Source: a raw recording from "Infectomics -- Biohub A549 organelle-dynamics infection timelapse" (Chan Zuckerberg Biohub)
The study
A collection of live A549 human lung adenocarcinoma cells with fluorescent organelle reporters, filmed in 3D over time on a label-free and light-sheet microscope, with or without flavivirus infection. With this marker there are 9 uninfected fields (well A2) and 45 dengue virus fields (MOI 5, five other wells).

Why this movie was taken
It is one uninfected control field from well A2, with no virus or vehicle added; it was not chosen for what it shows and may be uneventful. Left: light-sheet fluorescence, green = TOMM20 (mitochondria), magenta = pAL40 (viral infection reporter). From general knowledge, not the record, such sensors sit in the endoplasmic reticulum and move into the nucleus when cut by the viral protease. Right: label-free phase of the same field, one plane. 0.227 µm per pixel; 67 frames, 30 min apart, 4 to 37 h after the other wells were infected (taking the archive's time as the first frame). The fluorescence projection may not span the cells' whole depth; gamma is 0.7, contrast is fixed and the brightest parts can saturate. Bleaching, drift and focus are uncorrected. Fields of one well may overlap.

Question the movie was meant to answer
Without virus, how do the cells, their mitochondria and the reporter's location and brightness behave over this period, as a baseline for the infected wells?

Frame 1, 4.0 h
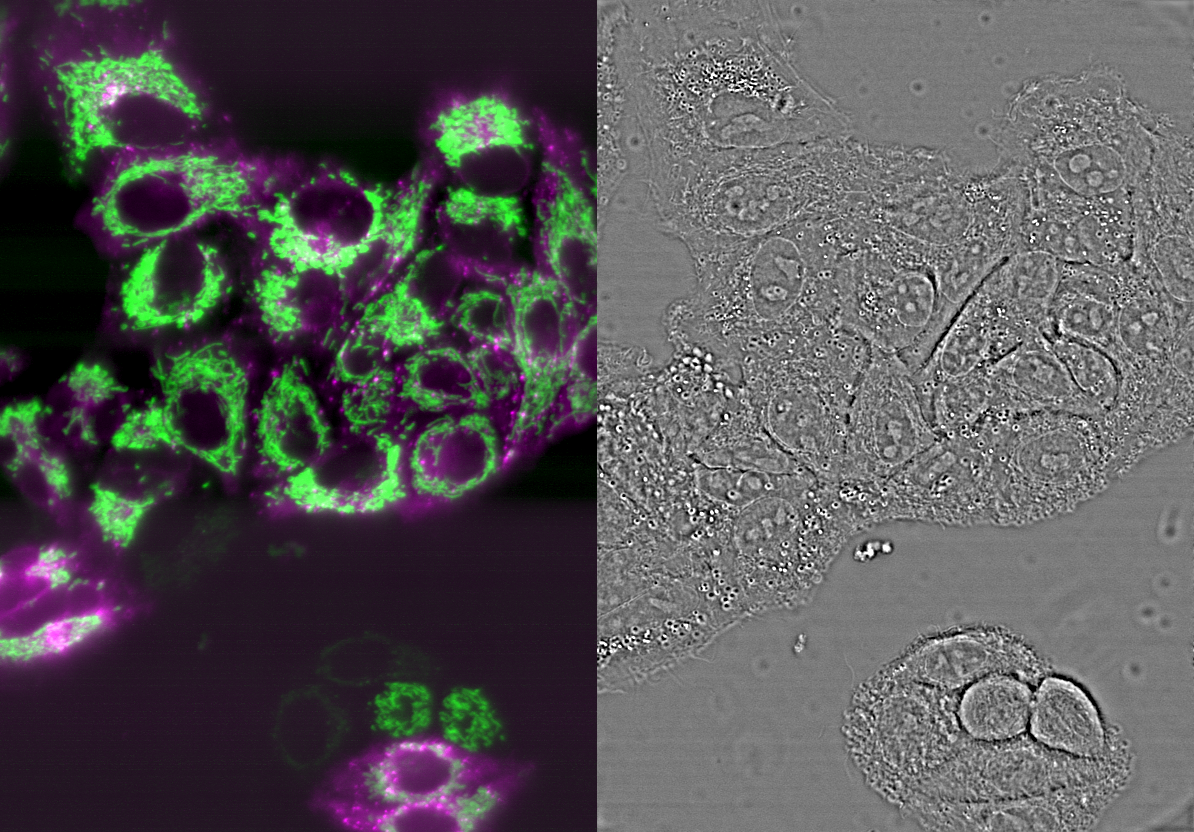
A549 cells are lung carcinoma cells that keep an epithelial habit, spreading as cohesive islands whose edges can migrate and whose cells keep dividing. TOMM20, a receptor of the outer-membrane import complex, outlines the mitochondria, which fuse, divide and travel along microtubules. The pAL40 reporter, if it works like related sensors, stays anchored at the ER until a viral protease frees it to enter the nucleus. Without virus, this field tests how much its location and brightness, and the mitochondria, vary through growth, crowding and division alone.

The cells now look healthy: they are spread, with intact nuclei and distinct nucleoli, and one large sheet and one small island border open substrate. Mitochondria encircle the nuclei, as threads in some cells and denser clumps in others, so network shape already differs without infection. The reporter is excluded from most nuclei, as expected for uncut sensor, and is bright around the nucleus in a few cells but faint or punctate in most, probably reflecting unequal expression. TOMM20 also varies, being barely detectable in some cells of the small island. There, two adjoining rounded cells carry short mitochondria scattered throughout; they are probably daughters of a recent division, though the division itself was not seen.

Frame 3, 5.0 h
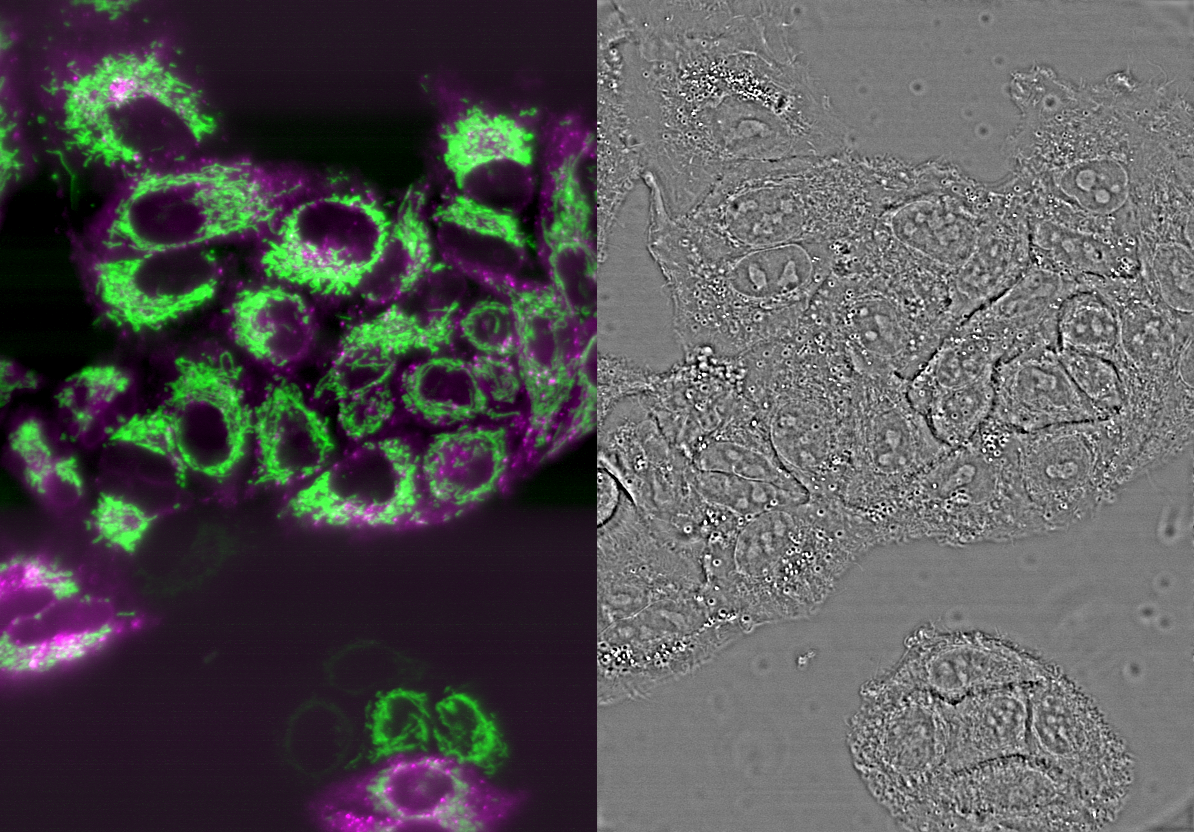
The pair in the small island is finishing its return to interphase, which supports the recent-division reading. By 4.5 h both cells have lost their rounded, refractile outline and flattened against their neighbours, and their nuclei already show nucleoli. Their scattered short mitochondria have become longer threads curving around each nucleus. In other cells, Drp1-driven fission breaks up the network in mitosis and fusion rebuilds it afterwards (PMC8595210); that probably happened here, although flattening also makes threads easier to see.

The large sheet stays cohesive while its cells shift. Beside the open notch, one nucleus turns from upright to nearly horizontal and its mitochondrial crescent turns with it, while the cell margin extends a narrow protrusion. At the field's left border, a mostly hidden cell shows a refractile, rounded edge at 5.0 h, possibly another mitosis that cannot be followed.

The reporter shows no clear nuclear entry. A cell at the sheet's lower edge gains puncta over its nucleus, but mitochondria appear there too, so this is probably cytoplasm above or below the nucleus in the projection, a useful caution for the infected wells.

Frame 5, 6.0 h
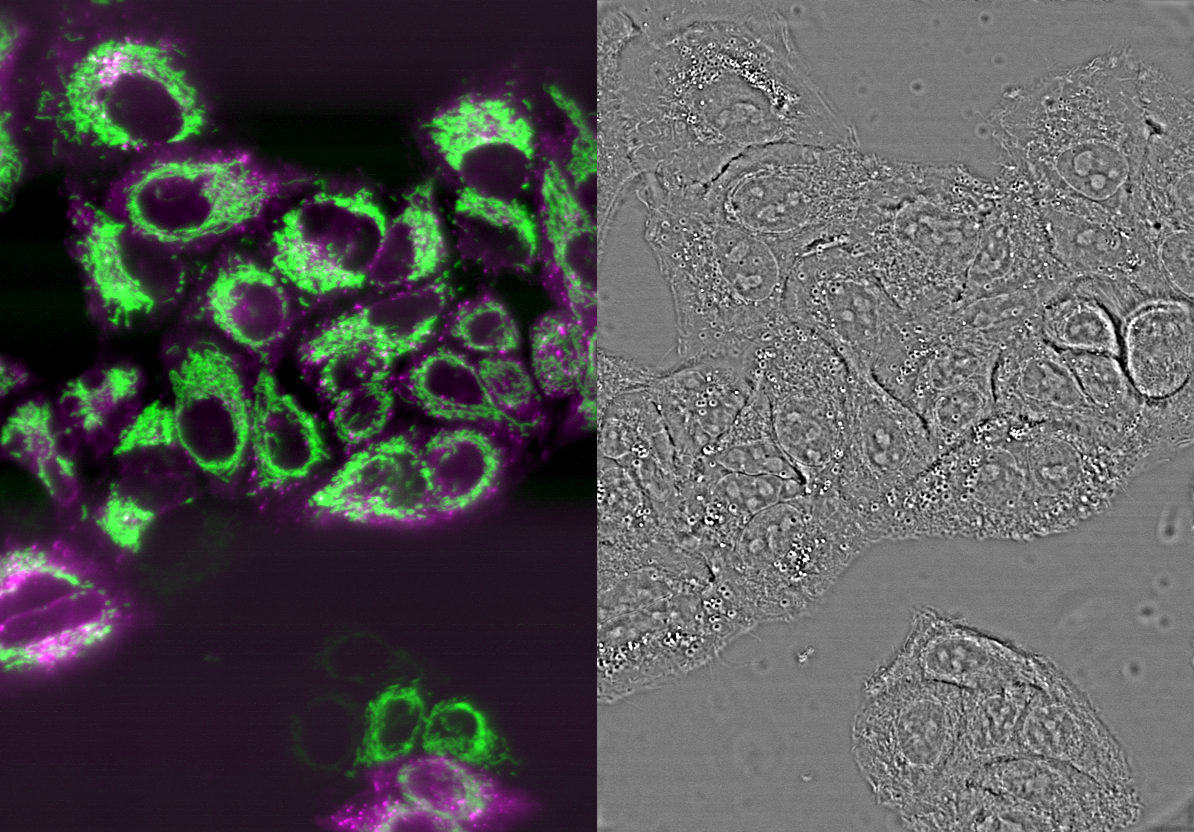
A cell at the right margin of the large sheet is probably entering mitosis. At 5.5 h it is still flat, with long mitochondria around a nucleus; by 6.0 h it is round and refractile, and TOMM20 marks shorter, more scattered mitochondria mixed with reporter throughout the cell. In other cells, mitotic entry weakens substrate adhesions, raises cortical tension and activates Drp1, which would explain both changes within 30 min. Condensed chromosomes cannot be resolved, so detachment or early death remains possible until it divides or respreads. Loss of a clear nuclear gap here need not mean reporter cleavage.

The notch-facing nucleus turns back toward upright and its mitochondria gather on the notch side, so the earlier rotation was part of ongoing remodelling. Mitochondria now overlie a nucleus at the lower edge, while its neighbour loses most of its overlying reporter puncta. That reversal supports cytoplasmic overlap rather than stable nuclear entry. The small island's daughters keep perinuclear mitochondrial networks.

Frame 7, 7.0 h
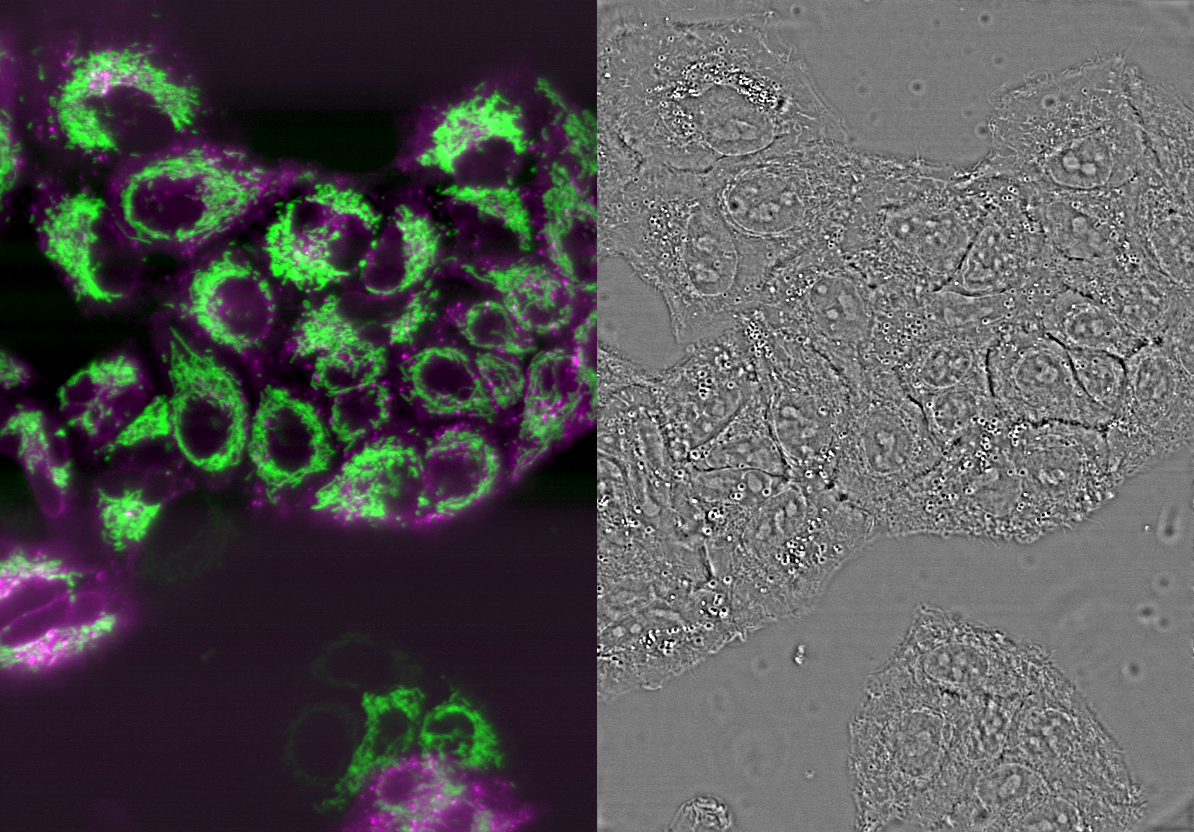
The rounded cell at the right margin has divided, which confirms mitosis and makes detachment or death unlikely. One round body at 6.0 h is replaced by two adjoining cells at 6.5 h, and by 7.0 h both are flat, with nuclei visible in phase. Anaphase and cytokinesis were missed, so they probably fell within one 30-min gap. In the daughters, TOMM20 marks threads gathering around each nucleus, repeating the recovery seen in the small island's pair. The nuclear gaps also return, so the reporter's mixing throughout the cell was a feature of mitosis rather than evidence of cleavage.

In a cell near the open upper margin of the large sheet, mitochondria and reporter puncta spread together over the nucleus by 6.5 h and stay there, again favouring overlying cytoplasm over nuclear entry. A neighbour deeper in the sheet draws its perinuclear threads into a tapering bundle, probably along microtubules as its shape changes. Daughters in the small island spread further, one extending its network toward the reporter-bright cell.

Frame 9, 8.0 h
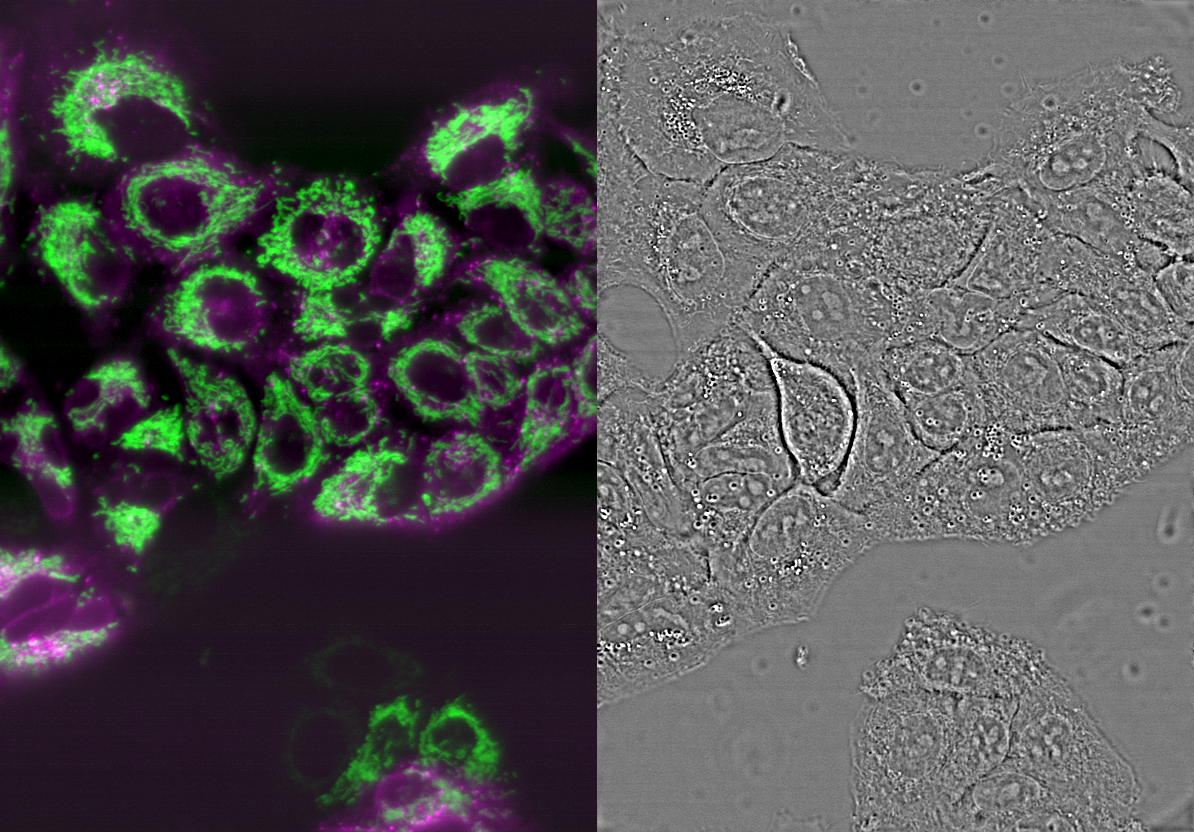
A cell deep in the large sheet, the one whose mitochondria earlier drew into a tapering bundle, is probably entering mitosis. It is still flat at 7.5 h, with mitochondria ringing a clear nucleus; by 8.0 h it has contracted into a refractile teardrop still joined to its neighbours by pointed ends, and short mitochondria lie across the former nuclear gap. This speed matches the earlier division, so the bundle may have been early retraction. Chromosomes are not resolved, so contraction without division or early extrusion remains possible.

In the cell near the open upper margin, most mitochondria withdraw into a ring of short pieces, while reporter puncta remain over the nucleus. Overlying mitochondria therefore do not always accompany the puncta, though overlying ER could still explain them. A neighbouring flat cell with visible nucleoli gains diffuse reporter signal over its nucleus without mitochondria. Without virus, ER above or below is more likely than cleavage, but nuclear entry cannot be excluded, so this signal alone would be weak evidence of infection.

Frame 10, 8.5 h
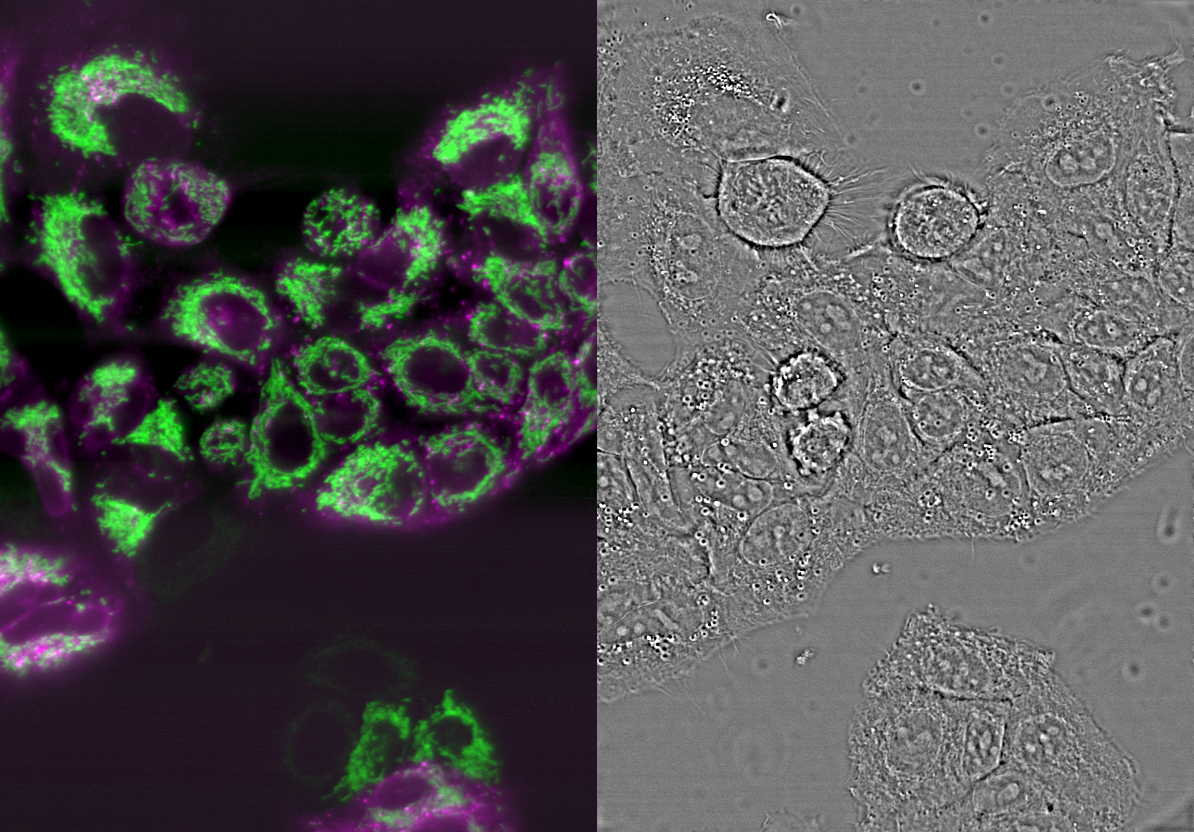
The teardrop cell has divided, so its contraction was mitotic rather than extrusion. Two similarly sized, refractile round cells now sit in its place with uneven, bleb-like outlines, each inheriting short mitochondria spread through the cell. The whole course from flat cell to separated pair took no more than about an hour.

Two cells along the open upper margin have rounded within 30 min, probably entering mitosis too. Thin fibres radiate from the first toward open substrate, probably retraction fibres that keep it anchored for respreading. Its mitochondria surround a central gap containing reporter, whereas the second has short, separate mitochondria throughout. This second cell is the one that had ringed short mitochondria and reporter puncta over its nucleus. That arrangement may therefore have been pre-mitotic remodelling, although the puncta appeared about two hours earlier. Division is needed to confirm either mitosis.

The neighbouring flat cell keeps diffuse reporter over its nucleus without rounding, so impending mitosis does not readily explain its signal.

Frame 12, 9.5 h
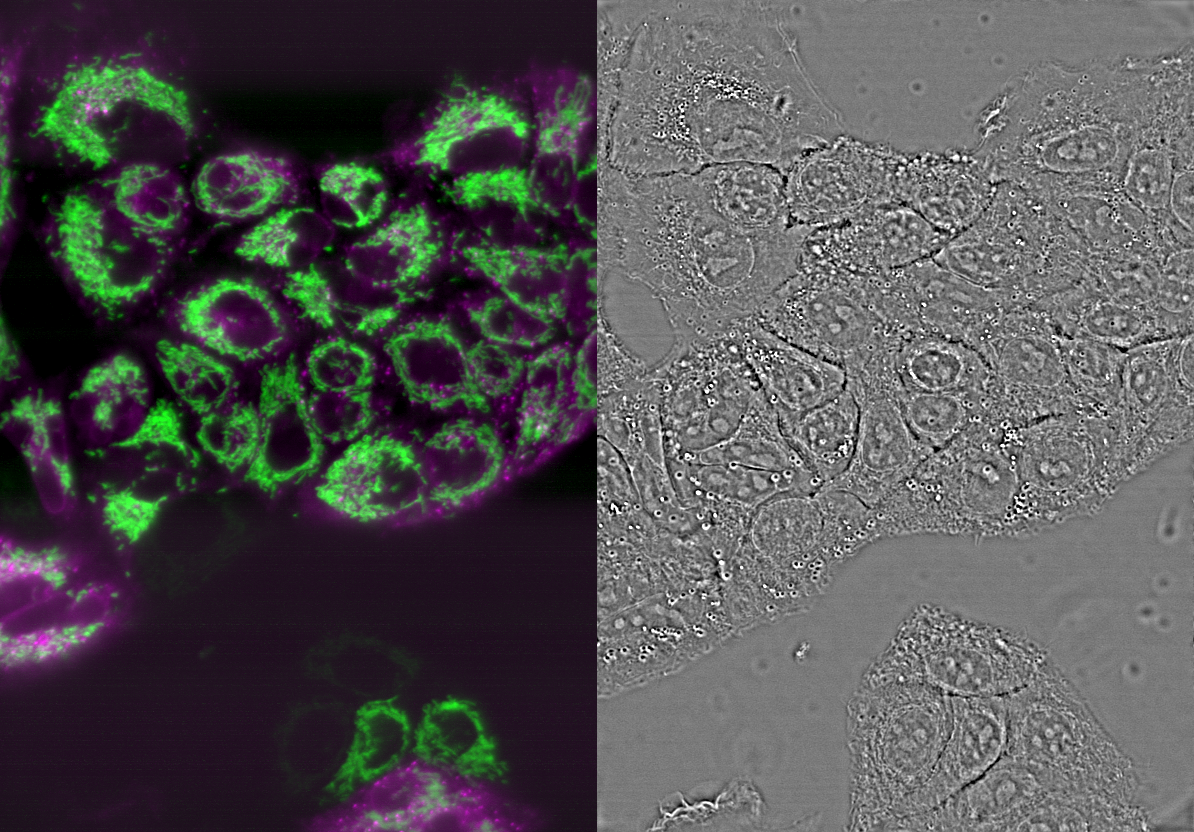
Both rounded cells on the open upper margin have divided, confirming that their rounding was mitotic. Each is two cells by 9.0 h, and by 9.5 h the daughters are flat, with nuclei visible in phase. The second pair recovers first: its mitochondria already cluster beside clear nuclear gaps at 9.0 h, while the first pair's are still scattered, reaching long, curved threads only by 9.5 h. The second cell therefore probably left mitosis earlier. One daughter of the first cell respreads where the fibres ran, consistent with retraction fibres guiding re-adhesion, and the daughters now bridge the open recess between the two mother cells.

The teardrop cell's daughters have also flattened and rebuilt perinuclear threads.

The second cell's progeny show little reporter over their nuclei, so its pre-mitotic puncta left no stable nuclear pool. One daughter of the first cell does show diffuse reporter there, as does a flat cell deeper in the sheet. Overlying ER is likely, but reporter trapped as the nuclear envelope reformed is possible in the daughter.

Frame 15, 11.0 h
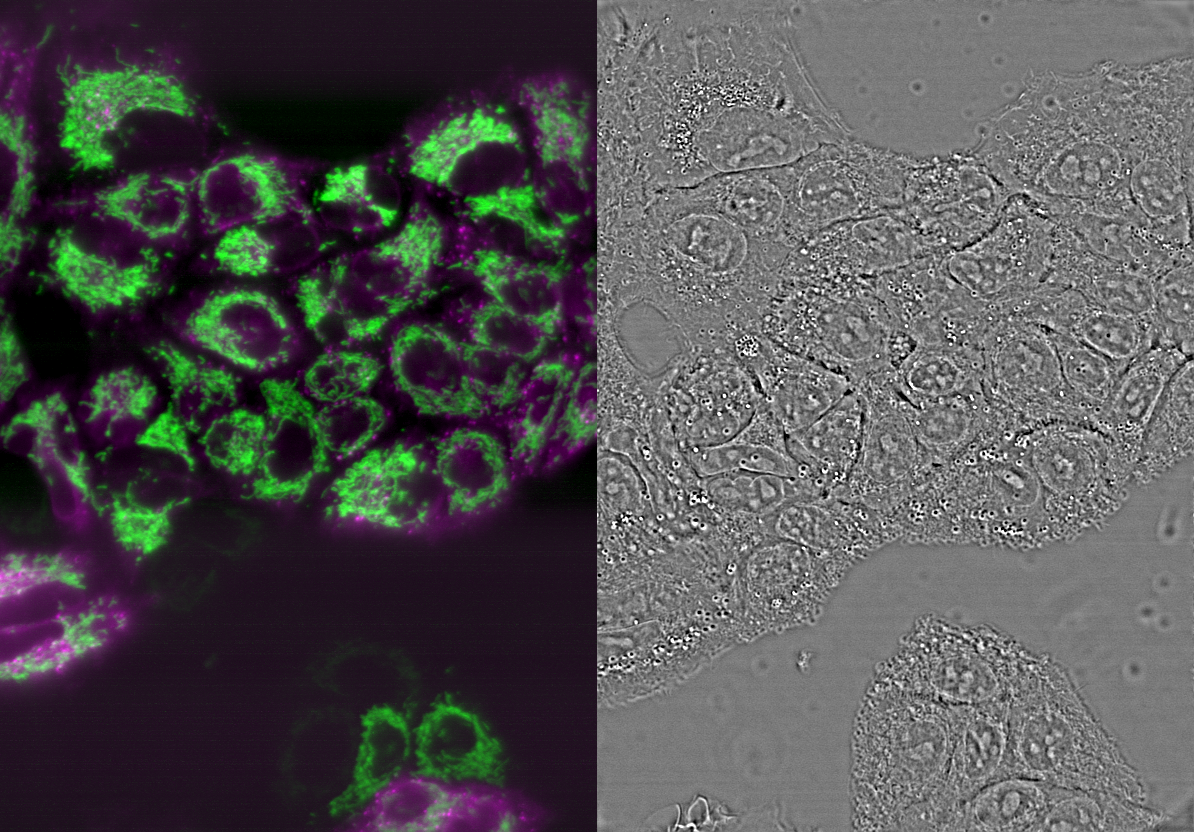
The large sheet is adding cells and sealing its internal gap. A cell at its lower edge has very probably divided: flat at 9.5 h, it is a refractile sphere fringed with short fibres at 10.0 h, and two adjoining nuclei occupy the flattened site by 10.5 to 11.0 h. Its TOMM20 is so faint that only phase reveals the event, so fluorescence alone would undercount divisions among low-expressing cells.

The side notch, already an enclosed oval space when the interval begins, shrinks from roughly 165 µm² at 9.5 h to 95 µm² at 11.0 h, so closure is gradual. Lamellipodial advance is probable, perhaps helped by contraction around the rim. In the bordering cell, the mitochondrial crescent swings beneath the nucleus to face the gap.

The upper-margin daughters stay flat and their margin becomes a smooth arc. One daughter of the second cell packs its mitochondria between two nuclear gaps from 10.0 h, so it may be binucleate, although two overlapping cells could look alike. The deep cell keeps its diffuse reporter over the nucleus with no obvious increase, giving no sign of progressive nuclear accumulation.

